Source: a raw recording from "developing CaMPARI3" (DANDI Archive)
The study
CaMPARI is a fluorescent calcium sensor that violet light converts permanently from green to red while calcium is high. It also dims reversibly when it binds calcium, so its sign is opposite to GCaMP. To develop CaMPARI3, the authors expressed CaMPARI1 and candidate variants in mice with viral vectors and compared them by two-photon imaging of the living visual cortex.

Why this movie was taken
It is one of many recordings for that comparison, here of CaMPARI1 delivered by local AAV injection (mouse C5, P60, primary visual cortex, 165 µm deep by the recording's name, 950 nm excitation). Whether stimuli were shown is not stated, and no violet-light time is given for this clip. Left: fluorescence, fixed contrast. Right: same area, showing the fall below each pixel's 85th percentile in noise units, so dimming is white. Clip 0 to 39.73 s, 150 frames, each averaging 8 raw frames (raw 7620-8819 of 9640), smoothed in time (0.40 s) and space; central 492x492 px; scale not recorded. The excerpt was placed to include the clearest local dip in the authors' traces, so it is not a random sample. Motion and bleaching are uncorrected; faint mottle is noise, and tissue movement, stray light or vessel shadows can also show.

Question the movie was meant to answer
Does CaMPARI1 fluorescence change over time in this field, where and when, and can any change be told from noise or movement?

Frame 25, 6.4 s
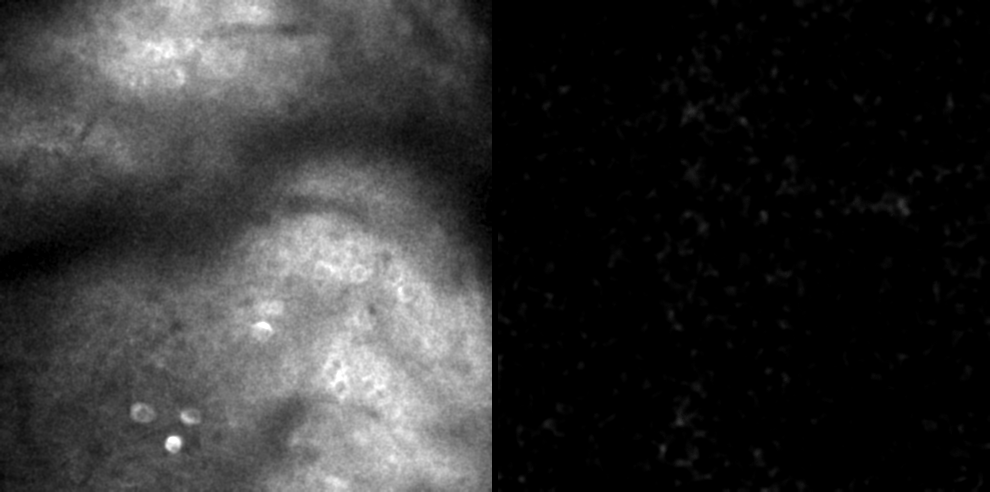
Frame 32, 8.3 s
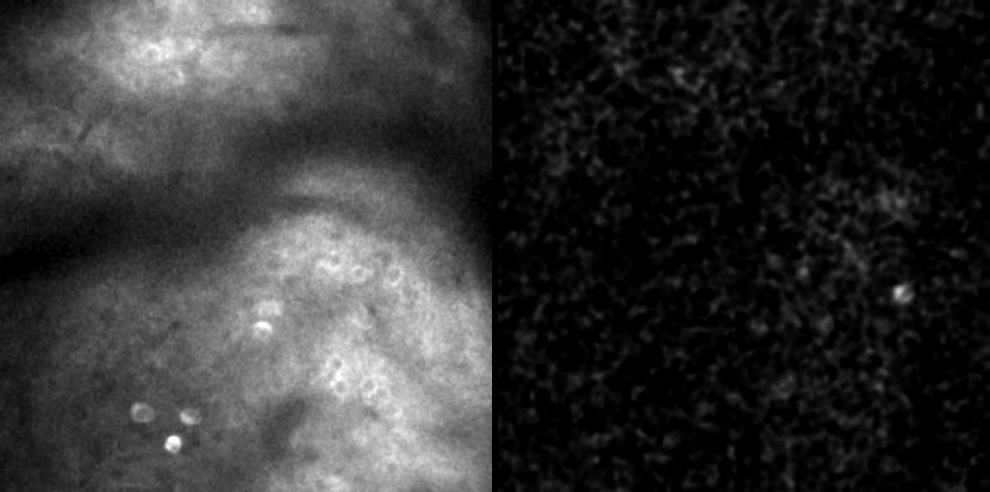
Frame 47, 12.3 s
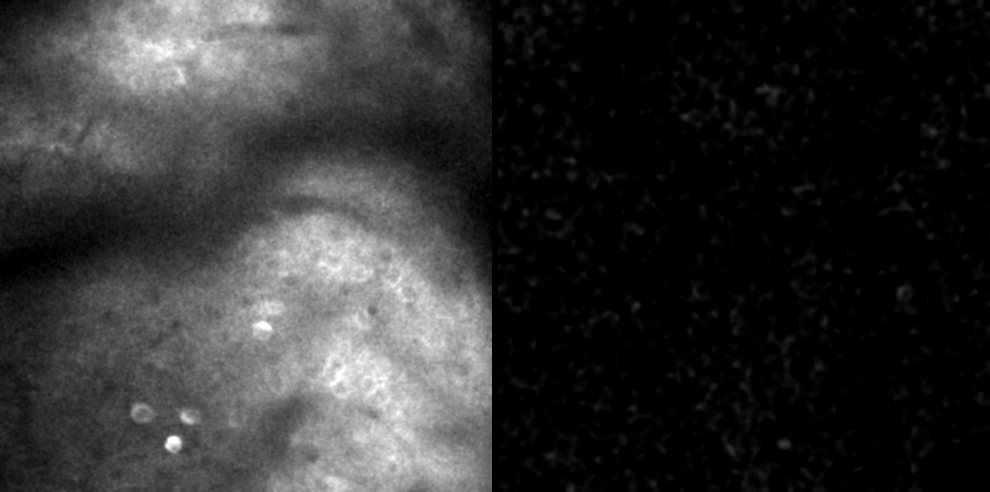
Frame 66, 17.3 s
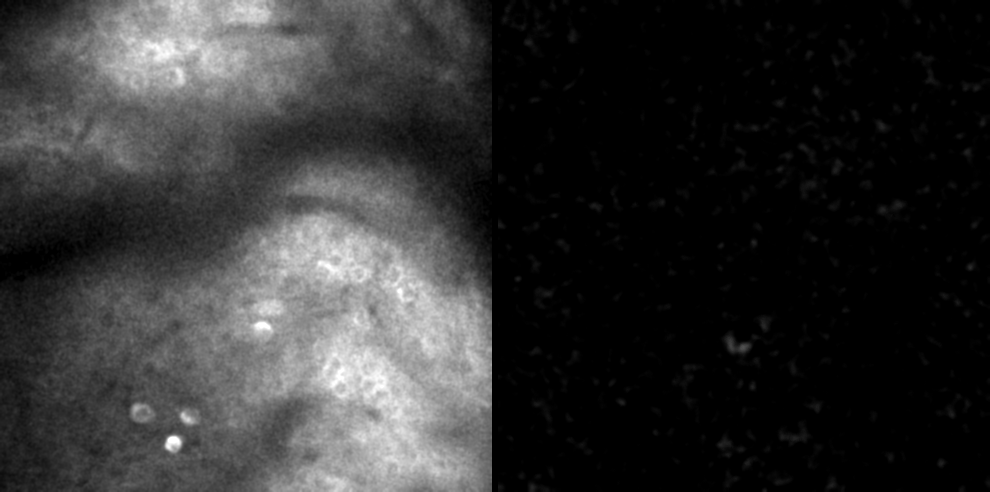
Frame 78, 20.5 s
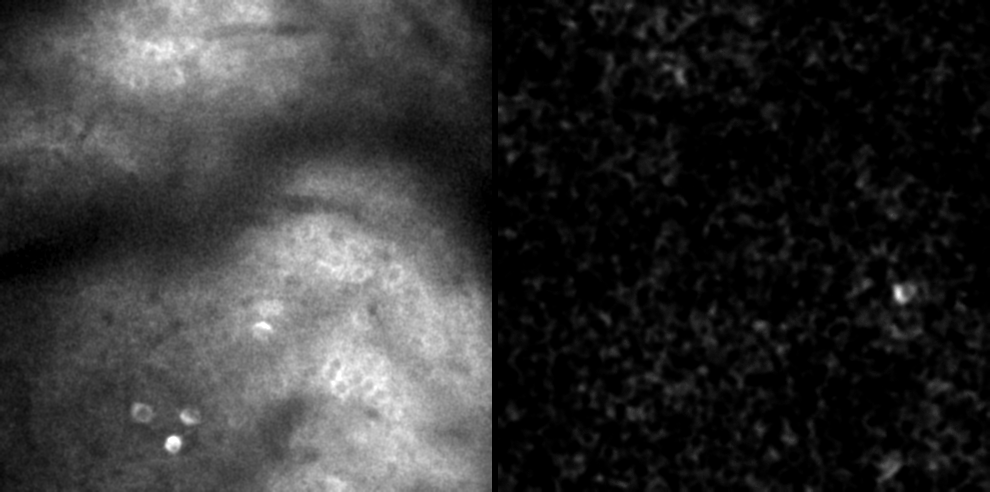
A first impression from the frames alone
Field-wide dimming recurs about every 6 s, with the larger cell responses on roughly every second cycle. Seen: the neuropil is dimmest near 3.2, 9-10, 15.7, 22-23, 27.7 (very weak), 33.6 and 39.7 s, so successive lows are about 6 s apart. The large soma dips fall near 9, 22 and 34 s, about 12 s apart, with weak cycles between. The notes treated these lows as separate episodes. Inference: a repeating stimulus, vasomotion, a slow arousal or breathing-related rhythm, or drive that recruits cells on alternate cycles. Seven lows picked by eye are few, and the 0 s low does not fit well.

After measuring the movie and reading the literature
Twelve-second field dimming fits a visual stimulus cycle
The view of mouse visual cortex dims by about 3-4% every 12 seconds, on nearly the same clock from the start of recording as in five other movies, so the likeliest cause is a repeated visual stimulus and not a 6-second brain or blood-vessel rhythm, although no stimulus log exists to prove it.

No stimulus log exists for this recording, so the cause below is inferred. What is seen is a 12 s cycle.

The first reader saw the field darken about every 6 s, with large cell responses on every second low. The lows are there, but they are two series. Three of three large drops, 3.0-4.3%, come 12 s apart; three smaller dips of about 1% fall between. The autocorrelation is positive at 12.0 s and negative near 6 s. Power near 6 s does exceed noise in this clip (p=0.009), but in only one of five other movies.

Cells take part on all three large drops: 3, 5 and 7 spots dim more than 5% below their surround, against none in blank sham windows or in the brightening direction. Different cells are largest on different cycles. That suits neurons preferring different stimuli, but tuning is untested.

All five other movies have the 12 s cycle. The six excerpts start anywhere from the first raw frame to frame 8441, yet 18 of 18 large falls lie from 0.8 s before to 1.4 s after one clock, 8 s plus 12.04 s per cycle. With period left free, the true alignment beats 400 of 400 random ones, though the best random one is close (53% against 51%). Three recordings shown from their start are quiet for 8 s and then drop. A spontaneous rhythm has no reason to follow acquisition; a stimulus program does. A CaMPARI2 paper used 4 s gratings and 8 s blanks at 950 nm and 30 Hz; a CaMPARI1 study offered the same timing.

Evidence against: this movie fits the shared clock worst, 1.1 s late, with 18% of lags fitting as well as the predicted one. One CaMPARI3 movie goes off the clock on two of five cycles. The recording length is not a whole number of 8-direction blocks.

Neuropil dimming is probably mostly calcium, since gratings drive strong coherent neuropil responses in V1, especially under light anaesthesia. Blood may contribute, because gratings also dim GFP there; vessel shadows and bright tissue follow the same course, so that comparison does not decide. In-plane shifts accompany the drops but are 0.1-0.35 px; axial motion is untested. Averaging and smoothing cannot create a shared 12 s clock, though excerpting on strong dips inflates their size.

The small mid-cycle dips are unexplained and absent on average in 16 other cycles.

The result is a correction: the apparent rhythm is most likely the stimulus schedule, a response already known. No CaMPARI3 paper was found.

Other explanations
1. Spontaneous rhythm (vasomotion, arousal, anaesthetised slow state). Right frequency band, and this clip alone cannot exclude it. Against: shared phase from file start over 3 subjects. About 5% for this clip.
2. Stimulus-evoked blood (haemodynamic occlusion) as sole cause of the neuropil part: 15-20%; a minor share is likely. For: gratings lower two-photon GFP signal in V1; loss is broad and multiplicative. Against: half-fall 0.07-1.07 s after 8+12k s in 16 of 16 cycles of other3-other6, early for blood, but true onset is unknown and the main and other2 falls are later (1.07-2.15 s); spots 5-12% below surround. The vessel-shadow comparison does not separate the two: amplitude and time course are alike. Vessel diameter was not measurable.
3. Brain movement. In-plane shift correlates with dimming in 6 of 6 movies (r=-0.42 to -0.93) but is only 0.1-0.35 px on the drops; axial movement is untested. About 3%.
4. Monitor light, laser or detector cycling. Light should add, not subtract; instrument drift would not pick out cells. About 2%.
5. Aliased breathing: under 1%; full-rate data were not available.
6. Mid-cycle dips: chance events in this clip (favoured), second harmonic of the response shape, or a late/stimulus-off response. Not separated.

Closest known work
Nearest: PMC6202339 (opened): CaMPARI2 in mouse V1, 950 nm, 30 Hz, gratings 4 s on, 8 s blank, cell fluorescence changes. Same timing; differs in sensor version, and neuropil was used for correction in the passages read.
PMC9871923 (opened): CaMPARI1 and CaMPARI2 in V1, 950 nm, 4 s gratings plus 4 or 8 s gray, dimming during stimuli. Same sensor; cells, not field-wide neuropil, in the passages read.
PMC5519560 (opened): V1 neuropil responses to gratings stronger and more reliable than somata, coherent over at least 200 um (OGB, GCaMP6s). Same biology, other sensors.
PMC12119086 (opened): gratings lower two-photon GFP signal by haemodynamic occlusion; the main rival.
PMC9998505 (search result only): vasomotion in rodent fMRI.
Left as new: nothing biological; only the inferred schedule of an unlabelled recording.

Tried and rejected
A shared 6 s period: joint fit 4% of variance, against 50% at 12.00 s; but p=0.009 within this clip. Mid-cycle dips as general: p=0.21, 16 cycles. An 8.0 s cycle, suggested by 9640 = 40 x 241 frames: no notable joint peak. Movement in plane too small. Light leak: wrong sign. Saturation: 0.05% of pixels. Vessel-shadow test: uninformative. My first clock fit (residual 0.35 s, 22 events) used windows centred on the expected times and so is biased; the unwindowed search of a check replaces it. The first offset test fixed the period; a check frees it.
Processing: 8- or 12-frame averaging and 0.40 s smoothing soften and slightly spread onsets but cannot make a 12 s cycle shared by clips with different averaging. The right panel's 85th-percentile baseline is not used here except for local dF/F; the cycle is in the left panel. Excerpting around strong dips could favour a dip in each clip, but not its repetition at file-locked times. Not possible: raw full-rate spectrum, stimulus or breathing log, vessel diameter, axial motion.

